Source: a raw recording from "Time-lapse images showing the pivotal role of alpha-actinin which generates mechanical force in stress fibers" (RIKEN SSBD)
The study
The authors express in mouse C2C12 myoblasts either an shRNA against all four isoforms of the actin crosslinker alpha-actinin (a knockdown) or a non-targeting shRNA. They record stress fibers by confocal time-lapse, GFP-actin by FRAP, and sparse cells by phase contrast on glass or soft (2.3 kPa) polyacrylamide gel.

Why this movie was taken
It is one of several 4-hour recordings for a single-cell migration assay, made so that control and knockdown cells can be compared on each substrate. This one is a non-targeting control on glass. Cells were seeded sparsely on fibronectin-coated glass and grown overnight. Grey is phase contrast (Nikon BioStation IM, 37 °C, 5% CO2), with no fluorescence. There are 25 frames, 10 min apart, 0 to 240 min; the field is 353 x 265 µm, 0.441 µm per pixel. No stimulus or drug is recorded. Seven focal planes 2 µm apart were taken; a single plane is shown throughout, so features at other heights may be blurred. Contrast is fixed and bright halos can clip; drift and background are uncorrected. Stationary blurred rings are probably out-of-focus material or optics, and whole-field brightness changes are probably instrumental (both inferred). The recording was not selected for what it shows.

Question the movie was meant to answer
How do individual control myoblasts on glass behave over four hours, in position and shape, as a reference for knockdown cells?

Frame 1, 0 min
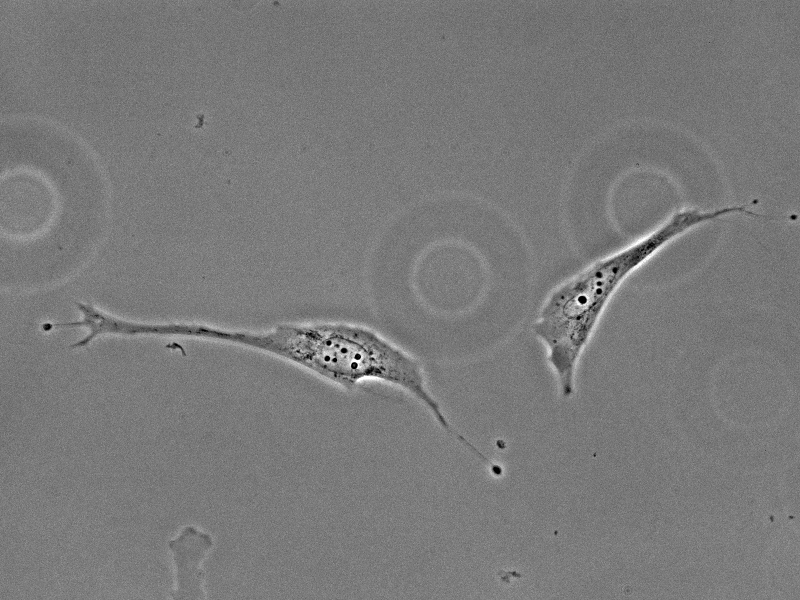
These are sparse C2C12 myoblasts, the proliferating precursors of skeletal muscle, spread on fibronectin-coated glass. Integrins clamp each cell to the fibronectin. In a crawling myoblast, actin polymerization pushes lamellipodia forward at the ends, while myosin II pulls on stress fibers anchored at focal adhesions, tensing the body and dragging the rear free. Alpha-actinin normally crosslinks actin in those fibers and links it to adhesions. The non-targeting shRNA should leave it in place, so these cells should show the baseline of movement and shape for comparison with knockdown cells. Phase contrast shows neither actin nor adhesions, so their roles here are inferred.

Both complete cells are already spread and elongated, as expected after a night on stiff substrate. The left cell is stretched between two ends: a long process that splays into a small fork, probably an exploring tip, and a shorter one thinning to a thread that ends in a dark bead, probably a retraction fiber still stuck to the glass. The right cell has a broader, ruffled-looking end, a candidate front, opposite a drawn-out tail with fine threads. A third cell's flat, blunt protrusion enters from below. Dark granules lie in and around the nuclear regions, nucleoli or lipid droplets. One frame cannot establish direction of travel.

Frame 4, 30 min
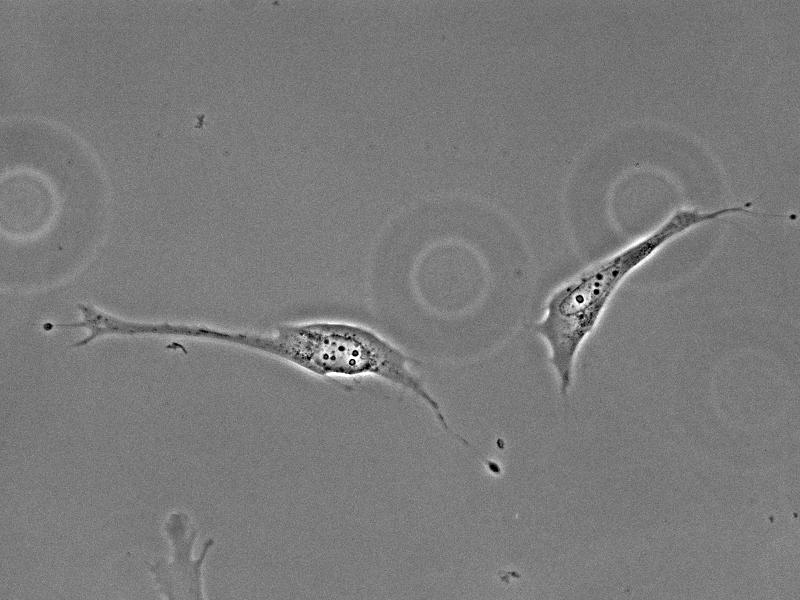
Over these 30 minutes, the two complete cells hold their ground and tighten, while the third cell does most of the exploring. The nuclei of the complete cells barely move. The left cell draws in the spur on its lower flank, leaving faint traces on the glass, and its margin becomes smoother with a brighter halo. It has probably lost a local adhesion and thickened under myosin tension, though a focus shift could add to the halo. Its shorter process thins, and the bead at its end is drawn out and pulled 1-2 µm toward the cell, consistent with a retraction fiber under load.

The right cell's broad end hollows inward between pinned points, so it is not acting as an advancing front. A small bead on its tail also shifts inward.

The third cell's blunt tip splits into fingers, and a side lobe appears and then largely withdraws. The tip gains only about 7 µm, suggesting that actin-driven protrusions are being tested and mostly discarded.

The left cell's fork is unchanged, so it looks more like an anchored end than the exploring tip I suggested.

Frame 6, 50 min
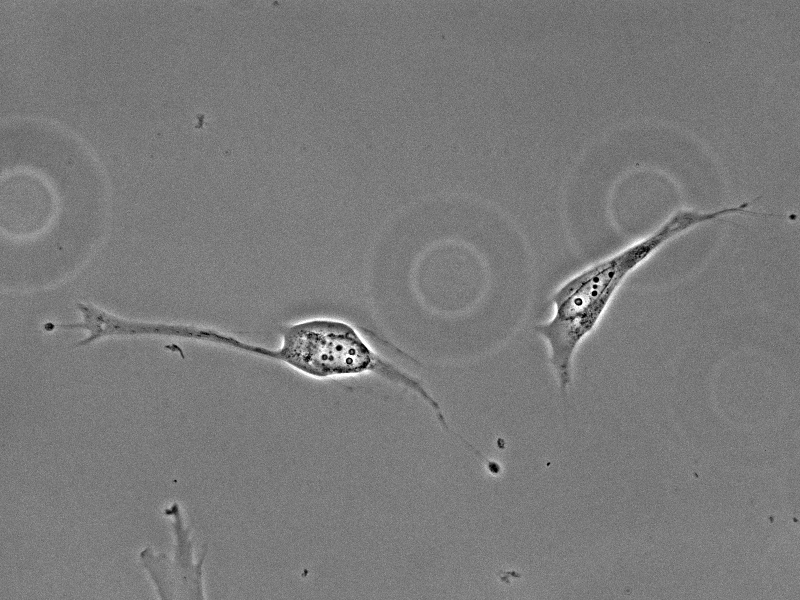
The left myoblast pulls its body inward while both ends stay fixed, so this is contraction without migration. By 40 min the cytoplasm has drawn up around the nucleus into a compact, bright-edged mound that joins its processes at abrupt shoulders, and by 50 min the mound is more compact still. Myosin II in the cortex is probably outpulling weakened adhesions under the body. A fine strand left from the upper flank shows where the margin was attached. Early mitotic rounding could look the same, but the nuclear granules persist and no condensed chromosomes are visible, so it remains open. The bead at the end of the shorter process plumps slightly but stays elongated and displaced toward the cell, and its thread is still visible, so the fiber is probably still under load.

The right cell's broad end hollows further between its pinned corners, while its nucleus hardly moves.

The third cell's tip narrows to a finger capped by a dark clump, perhaps folded membrane or captured debris. Its side lobe has re-extended, supporting repeated protrusion and withdrawal with little net gain.

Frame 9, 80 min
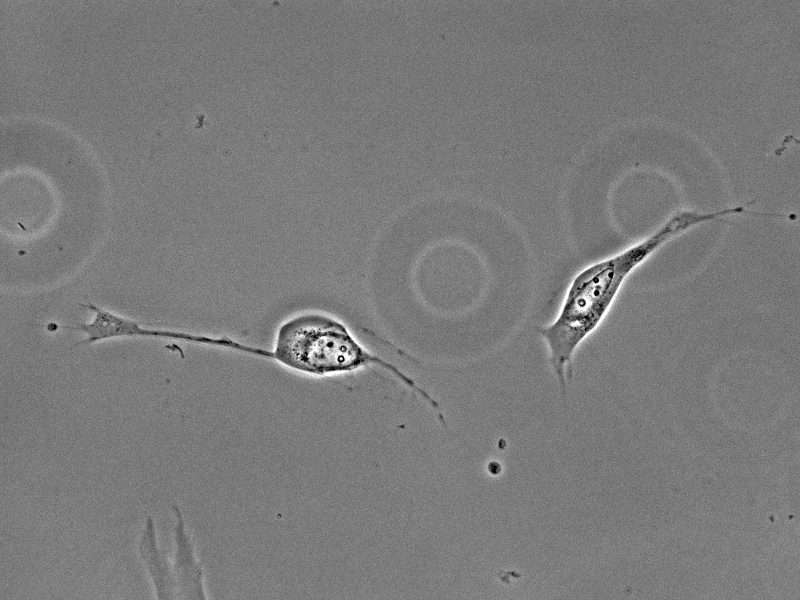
The left myoblast keeps gathering cytoplasm into its body, and both processes are drained to thin cables while their ends stay stuck. The body rounds up and its nucleus shifts only about 4 µm toward the fork. At the fork, cytoplasm fills the notches between the prongs to make a granular triangular pad, but its corners do not advance, which suggests an adherent end rather than a spreading one. By 70 min the thread to the bead is no longer visible, and by 80 min the bead has rounded and sprung back nearly 1 µm, as expected if a loaded fiber let go. The process tip stays put, so an adhesion at the tip itself likely holds it. A clear nucleus with dark granules persists, so the cell shows no sign of nuclear envelope breakdown, though mitotic entry is not excluded.

The right myoblast's upper corner lets go by 70 min, erasing the notch and smoothing the flank into a spindle, while its lower tip splits into two.

The third cell's side lobe surges nearly 20 µm by 60 min, then narrows to a spike. The clump on its neighbouring finger disappears as that tip thins, and by 70 min both fingertips are dark, so a transiently thickened or folded tip is likelier than captured debris.

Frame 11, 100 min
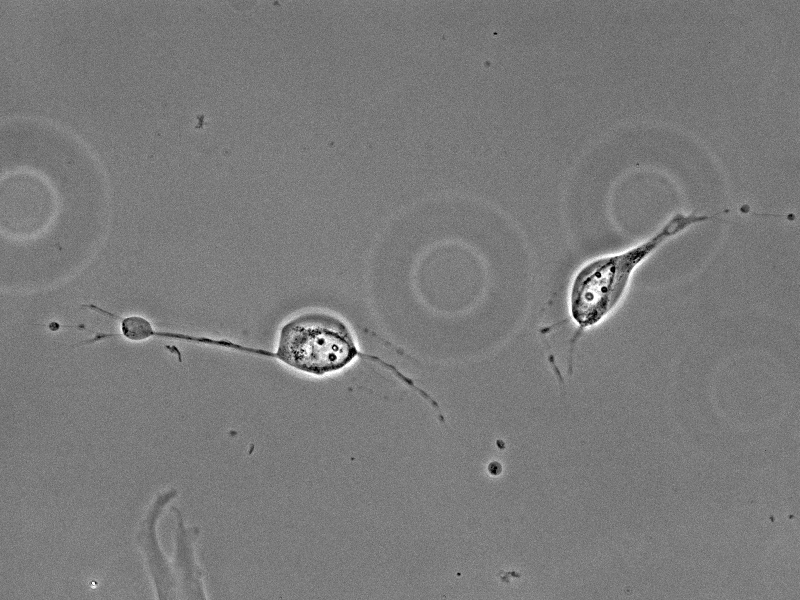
Retraction now spreads to the ends of both complete myoblasts. By 90 min the left cell's granular pad has collapsed into a rounded bulb, leaving fine fibers running to its old corners. This revises my reading of the pad as a firmly adherent end: its broad underside released, while a few points kept hold. The bulb is probably cytoplasm gathered by membrane and cortical tension. The body stays rounded and in place.

The right myoblast follows. Its broad end hollows by 90 min, and by 100 min the cytoplasm has drawn up against the nucleus, leaving beaded retraction fibers, some apparently severed. Its tail tip also withdraws about 13 µm, leaving a bead behind, while the nucleus shifts only about 4 µm tailward, so this is mainly contraction. Nucleoli persist in both cells, so neither shows mitotic nuclear breakdown.

The third cell's left finger widens, advances about 12 µm and curls toward its neighbour, so contraction is not uniform across the field.

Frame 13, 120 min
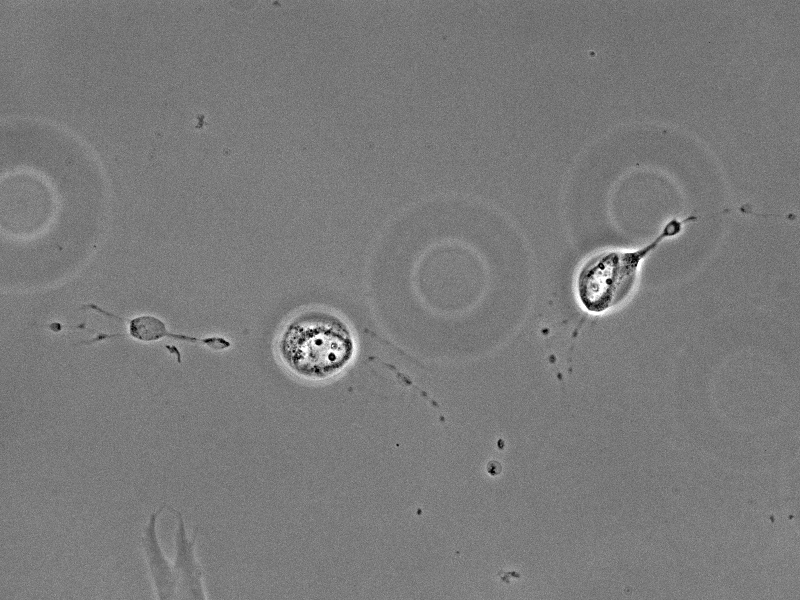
The left myoblast now severs itself from both processes. By 110 min the shorter one has parted from the body and become a string of beads; by 120 min the long one has broken near the body, its cut end rounding into a swelling about 25 µm away. The stranded bulb lies about 5 µm closer to the body but is still held by its fork fibers, probably displaced while the cable was pulling. Beading is typical of membrane tubes whose tension overwhelms weakened actin support. The round body stays put, so adhesion under it probably survives. Nucleoli-like granules in a clear nucleus after about an hour of rounding make ordinary mitosis less likely, while absent blebbing gives no sign of apoptosis. Stress-induced detachment is possible: in other cells, partial loss of adhesion alone can trigger actomyosin-driven rounding that leaves retraction fibers (PMC10165398).

The right myoblast follows with a delay: its rear fibers mostly break into beads, its tail thins to a bulb, and its nucleus shifts about 4-5 µm tailward.

The third cell remains active: its right finger throws out a side lobe of about 10 µm by 110 min, then loses it, while the left finger withdraws from its recent gain. By 120 min both are thin spikes, joined by a faint arching thread that is probably a retraction fiber.

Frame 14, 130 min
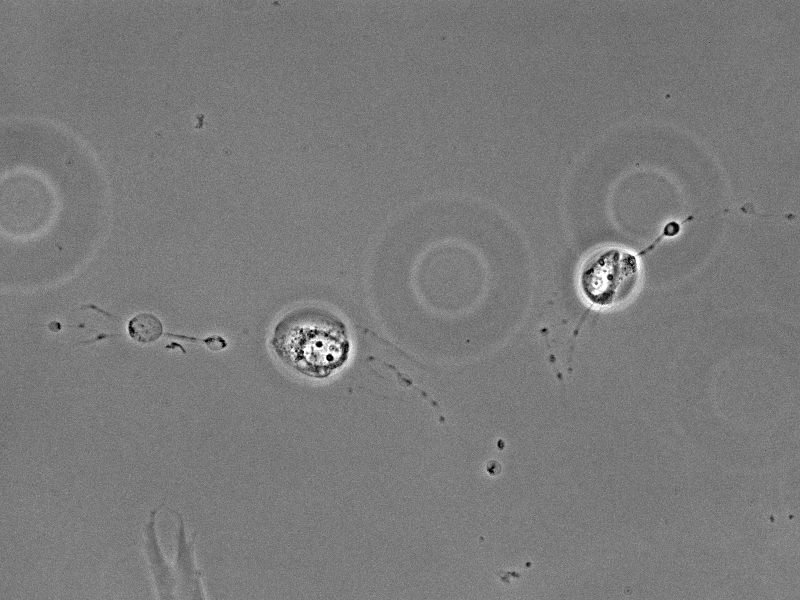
The left myoblast breaks its rounded symmetry and bulges toward its severed long process, while the right one completes its rounding. On the left cell, a granule-poor margin lies about 5 µm past the old edge and ends in a corner, with a smaller clear lobe below. The bulge is probably driven by internal pressure and swelling: the cell's halo has dimmed, its cytoplasm has paled, clear pockets appear beside the nucleus, and the nucleus itself begins to shrink, its nucleoli drawing about 1 µm closer together. Actin-driven respreading could also give a grey, angular margin, so it is not excluded. The body has changed shape rather than moved, and a still-intact nucleus further disfavours mitosis.

The right myoblast's tapered neck is absorbed into a round body, leaving the tail as a beaded thread with a rounder bulb. It repeats the left cell's sequence, but its lag has shortened from about 50 minutes at first compaction to 10-20 minutes.

The stranded bulb becomes nearly spherical and paler, its short axis growing from about 9 µm at 110 min to 12 µm, so it is swelling or leaking as it loses its cytoskeletal shape. Its fork fibers thin but keep their anchor points. The third cell barely changes.

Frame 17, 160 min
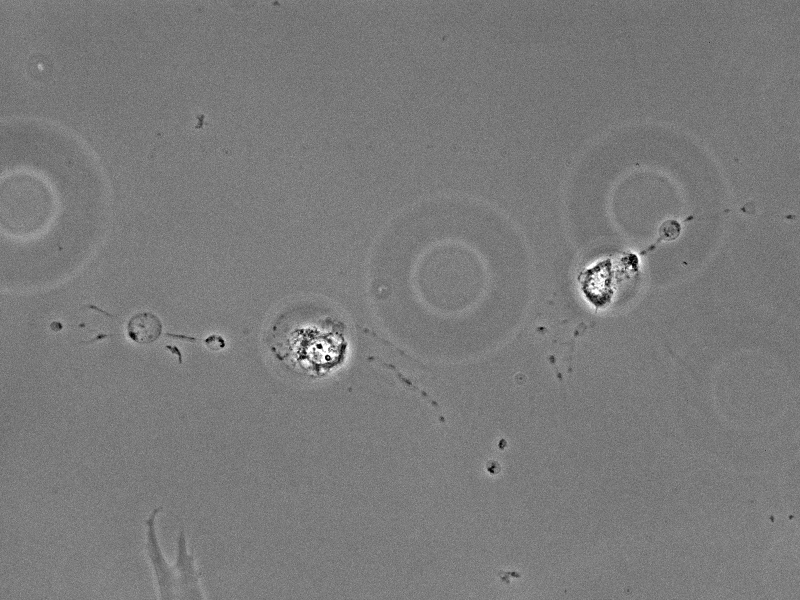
Both rounded myoblasts now look as if they are dying rather than recovering. Their halos fade while pale cytoplasm balloons around darker, clumped granules, as expected if the membrane fails to control ions and water, diluting or leaking the cytosol. Small adherent fragments stay sharp, so defocus alone is unlikely.

The left myoblast's bulge rounds into a clear dome whose faint outer rim creeps a few micrometres farther out without forming a lamella, while granules gather around the nucleus. The right myoblast's granules compact around its nucleus and at the tail base, beside a clear bulge. Its lower pole is drawn to a point, probably by a remaining fiber. Its tail bulb fades as it widens from about 7 to 9.5 µm, directly supporting swelling there. The nuclei do the opposite of the cytoplasm: since 120 min both have shrunk, from about 18-19 to 14 µm long, and the right one's nucleoli have become indistinct.

The ending is therefore lytic, but its route is open. No nuclear fragmentation or vigorous blebbing is visible, which favours necrosis-like injury. Yet in other cultured cells gradual rounding marks the apoptotic type, which can end in secondary necrosis, while primary lytic death leaves cells adherent (PMC6994697). Permeability was not tested and the trigger is unknown. The third cell stays attached and keeps its spikes, although its right one shortens and narrows, so the collapse is not field-wide.

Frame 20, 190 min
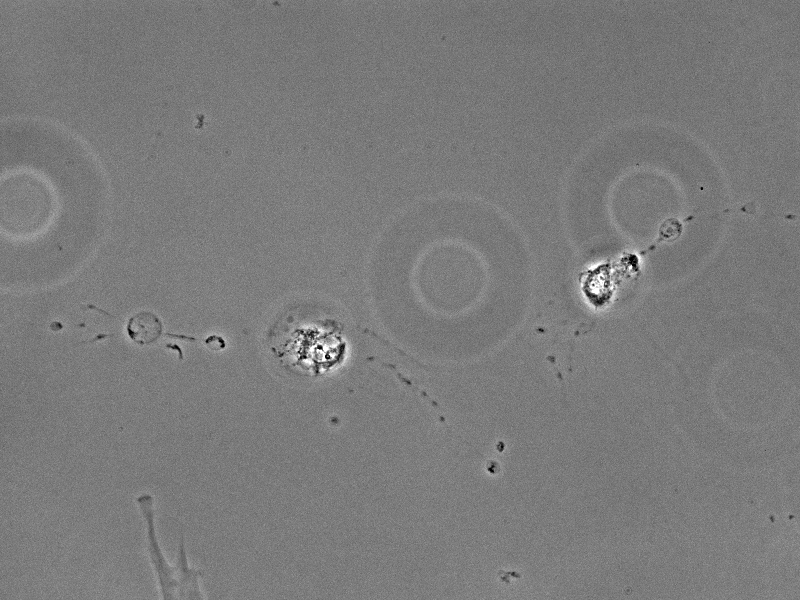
The two rounded myoblasts have nearly stopped changing, which supports the view that they are dead or close to it. Their granules and nucleoli keep almost the same arrangement for 30 minutes, with no new protrusions or displacement of the body. The left cell's pale dome and the stranded bulb no longer enlarge noticeably, so their swelling has probably reached a plateau as ions and water equilibrate across damaged membranes. The right cell's tail bulb lags behind, still widening by about a micrometre as it pales. The right cell's lower point blunts by 180 min, probably because its last fiber lost tension. The beaded fragments remain in place, showing that residual attachment to the glass does not require an active cell body.

The third myoblast remains motile. Its left finger straightens away from its neighbour, and by 190 min its tip has spread into a blunt pad about 8 µm from its earlier position, while the right finger thins and a small spur forms near its base. Renewed actin assembly and adhesion at the pad are likely, making a general failure of culture conditions less likely.

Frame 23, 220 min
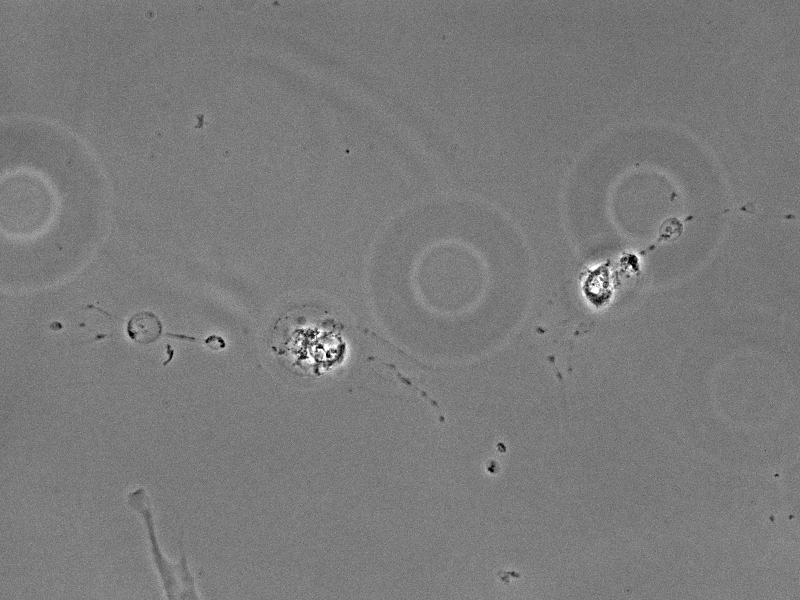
Only the third myoblast still behaves as a living, crawling cell. It holds its left finger almost still until 200 min, builds lobes along the sides of the tip by 210 min, and by 220 min has a rounded pad about 5 µm farther out, away from its right finger. That finger meanwhile withdraws by roughly the same distance. Actin assembly and new adhesion are probably favouring one protrusion while the other loses support, but the cell body lies outside the field, so this is not measurable migration.

The two rounded myoblasts neither respread nor move, which further supports death. The left cell's nucleoli stay in place while a few granules show up in its pale dome, probably drifting passively in dilute cytosol. In the right cell, the granules bridging the nuclear region and the tail base thin out, so the two clumps look more separate. The stranded bulb and the beaded fragments keep their size and their places, so they too are passive remnants held by residual attachment.

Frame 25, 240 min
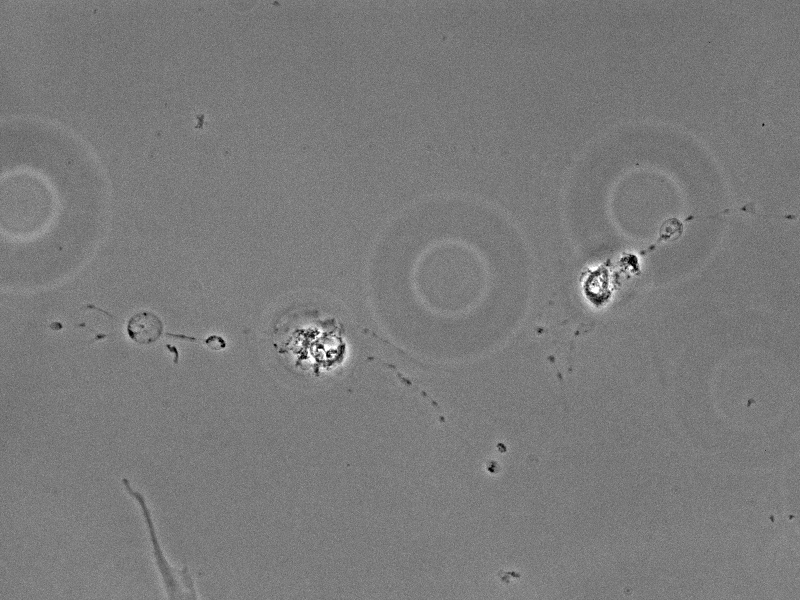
The third myoblast trades its broad pad for a narrow probe. By 230 min the pad has collapsed into a tapered tip, which by 240 min reaches about 5 µm past the pad's former edge in the same direction, with a slight kink behind it. The right finger keeps shortening. The pad's adhesions were probably too weak or short-lived to hold a spread lamella, while actin still pushed the thin tip outward, so my suggestion of new adhesion there holds only briefly.

The two collapsed myoblasts stay in place without respreading. Granules shift slightly in the left cell's dome and the stranded bulb, consistent with passive motion.

Over four hours, neither complete control cell migrated measurably: each contracted, tore from its processes, then swelled and probably died. Their small nuclear shifts should not count as crawling. Because this is the non-targeting control, alpha-actinin knockdown is not required for such collapse; the trigger remains unknown.

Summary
C2C12 myoblasts hold their shape on fibronectin by balancing actin-driven protrusion and integrin adhesion against myosin tension. Phase contrast shows only the outcome, so these molecular roles are inferred. Two complete cells began spread and elongated. The left cell tightened from 30 min, gathered its cytoplasm around the nucleus by 50 min and rounded progressively from 80 to 120 min, while the ends of its processes at first stayed stuck. Its end pad collapsed by 90 min, and by 120 min both processes had broken. The right cell followed, compacting by 100 min and rounding by 130 min, when the left cell bulged and paled. By 160 min both bodies had pale, ballooned cytoplasm around clumped granules and shrunken nuclei. They then scarcely changed to 240 min, so they probably died with a lytic, swelling ending. Whether this was primary necrosis or apoptosis passing into secondary necrosis is unresolved. A third, partly visible cell kept extending and withdrawing protrusions throughout, ending with one long, thin probe.

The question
The movie answers this partly. Neither complete control myoblast migrated measurably: the nuclei shifted by several micrometres, mostly during contraction, and the bodies stayed in place (0, 80 and 120 min). Shape changed greatly, from spindle to round body (0 to 130 min) to swollen remnant (160 to 240 min). The third cell shows living protrusive behaviour (80, 190 and 240 min), but its body is outside the field, so its speed cannot be measured. As a reference for healthy migration, two probably dying cells are poor: in three other control recordings from this assay, all five complete cells stayed spread for four hours, and one travelled tens of micrometres. Tracks should be cut or flagged at the onset of collapse, about 40 min on the left and 90 min on the right. Comparison with knockdown needs many more cells.

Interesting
1. Detached, nucleus-free fragments rounded and paled much as the cell bodies did (120 to 190 min). Loss of volume control may be local to membrane and cytoplasm, needing no continuing nuclear programme. The rounding is clear; the cause is uncertain, since severing itself may cause leakage. Test with propidium iodide, a calcium reporter and osmotic protection.

2. Both complete cells collapsed in similar order, and they converged: about 50 min apart at first compaction, but only 10 to 20 min apart at rounding and loss of the halo, while the third stayed active. This could reflect cumulative stress, such as light or transfection/selection, with differing tolerance; the third cell's body may also have received less light. A knockdown recording shows a cell losing its processes and ballooning in the same way, so the cause need not be genotype. The sequence is well supported, the cause a guess. Compare light doses, non-imaged wells, untransfected cells and caspase or necroptosis inhibitors.

3. The third cell's left finger extended while its right one shortened (190 to 240 min). Protrusions may compete for actin, membrane or signals, though independent fluctuation could explain one such case. Confidence is low. Test by imaging actin and Rac activity in whole cells, and locally activating Rac in one protrusion.

